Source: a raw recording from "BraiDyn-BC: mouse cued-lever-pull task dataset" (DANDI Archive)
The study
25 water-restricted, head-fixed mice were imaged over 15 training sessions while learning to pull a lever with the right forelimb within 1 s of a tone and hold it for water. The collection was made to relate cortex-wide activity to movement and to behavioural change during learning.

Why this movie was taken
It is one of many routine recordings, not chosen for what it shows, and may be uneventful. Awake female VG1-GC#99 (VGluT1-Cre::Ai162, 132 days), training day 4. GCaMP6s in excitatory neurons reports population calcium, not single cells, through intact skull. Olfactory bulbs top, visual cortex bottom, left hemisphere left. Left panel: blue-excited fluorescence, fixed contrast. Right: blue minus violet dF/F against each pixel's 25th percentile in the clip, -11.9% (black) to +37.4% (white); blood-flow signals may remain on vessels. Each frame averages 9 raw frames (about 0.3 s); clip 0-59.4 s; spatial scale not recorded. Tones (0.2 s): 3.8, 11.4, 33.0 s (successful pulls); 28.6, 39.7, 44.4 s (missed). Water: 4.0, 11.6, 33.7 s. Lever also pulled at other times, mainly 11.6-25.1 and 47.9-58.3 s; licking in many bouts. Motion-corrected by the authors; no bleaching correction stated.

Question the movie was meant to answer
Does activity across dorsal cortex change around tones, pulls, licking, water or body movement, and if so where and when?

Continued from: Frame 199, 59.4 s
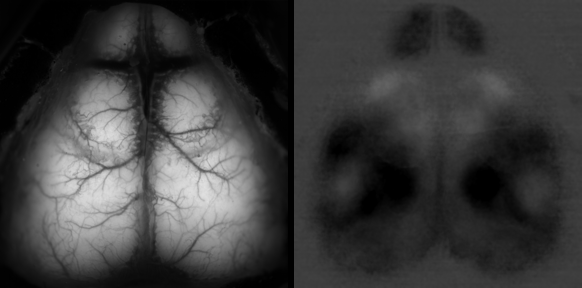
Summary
Excitatory cortical neurons in this awake mouse cycle between active and quiet states that follow its movements. GCaMP6s reports pooled calcium and outlasts the spikes; 'below baseline' means below each pixel's own quietest-quarter level, so troughs need not be active suppression. Activity is widespread at 0.0 s, and right lateral somatosensory cortex bursts at 2.1–2.4 s. The first rewarded pull (4.2 s) recruits both hemispheres, strongest in left forelimb cortex, then paired medial parietal patches and frontal cortex to 7.5 s. Thereafter a loose sequence recurs: frontal and lateral sensorimotor cortex rise, parietal and posterior cortex follow, often with late bulb activity (17.1, 36.0 s), and much of the cortex then falls. Deep bilateral troughs reach their minima near 14.7, 20.4, 26.7, 38.4, 41.1, 46.8, 51.6–52.5 and 58.5 s, all when licking had paused or ended; a shallow dip at 57.0 s did not. Raw fluorescence falls too, by a similar amount in several troughs, so blood absorption is not their main cause. At 59.4 s anterolateral frontal cortex is active while medial parietal patches and the posterior barrel border remain low.

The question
Yes for licking and body movement, weakly for the rest. During recorded licking, anterolateral frontal, forelimb, medial parietal and far-lateral cortex average about 8–9% above non-licking times on both sides, more than expected from time-shifted lick records; visual cortex and bulbs show no clear difference. Frontal cortex rises sharply as licking resumes (27.1, 32.1, 42.9, 52.9 s). Cortex-wide signal also tracks body load in 2 s bins (r about 0.8). Other mice show licking- and body-related signals in these frontal and hindlimb areas (PMC7332290). Pulling adds no consistent left–right forelimb difference: left forelimb cortex leads at 4.2 s, but the second pull (12.0 s) lacks a clear focus and the third (33.6–33.9 s) is bilateral. Medial parietal patches follow all three rewards but also missed tones (29.4, 45.0 s), mostly while licking. No distinct tone response stands out among six tones, because activity was often already changing. Licking, pulling and body movement overlap, so cause is not separated.

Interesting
1. Deep troughs fall when licking has paused, and recover frontal or medial cortex first, lateral somatosensory and often medial parietal cortex later (15.0–15.6, 27.0, 52.2–53.1 s). Lost orofacial drive is likely, but the frontal rebound at 59.1 s came without a recorded lick, and another mouse of this dataset with no licks also shows large cortical swings, so internal state may contribute. Confidence is high in the timing, moderate in the link. Face video, pupil and EEG aligned to lick onsets would test it.

2. The bulbs often brighten and fade after the cortex, by about 0.6 s overall (35.7, 41.4–41.7, 43.8–45.0, 48.9 s). Sniffing late in each bout could explain this; so could slow bulb calcium or blood signal. Confidence is moderate. Respiration recording, with naris block, would separate these.

3. Right lateral somatosensory cortex bursts strongly, with weaker left and frontal partners (2.1–2.4, 49.5–50.1 s), despite right-forelimb pulling. Left whisker or face contact is a guess; spontaneous bursting is possible. Confidence is high in the asymmetry, low in its source. Whisker video, trimming and mapped barrel stimulation would test it.

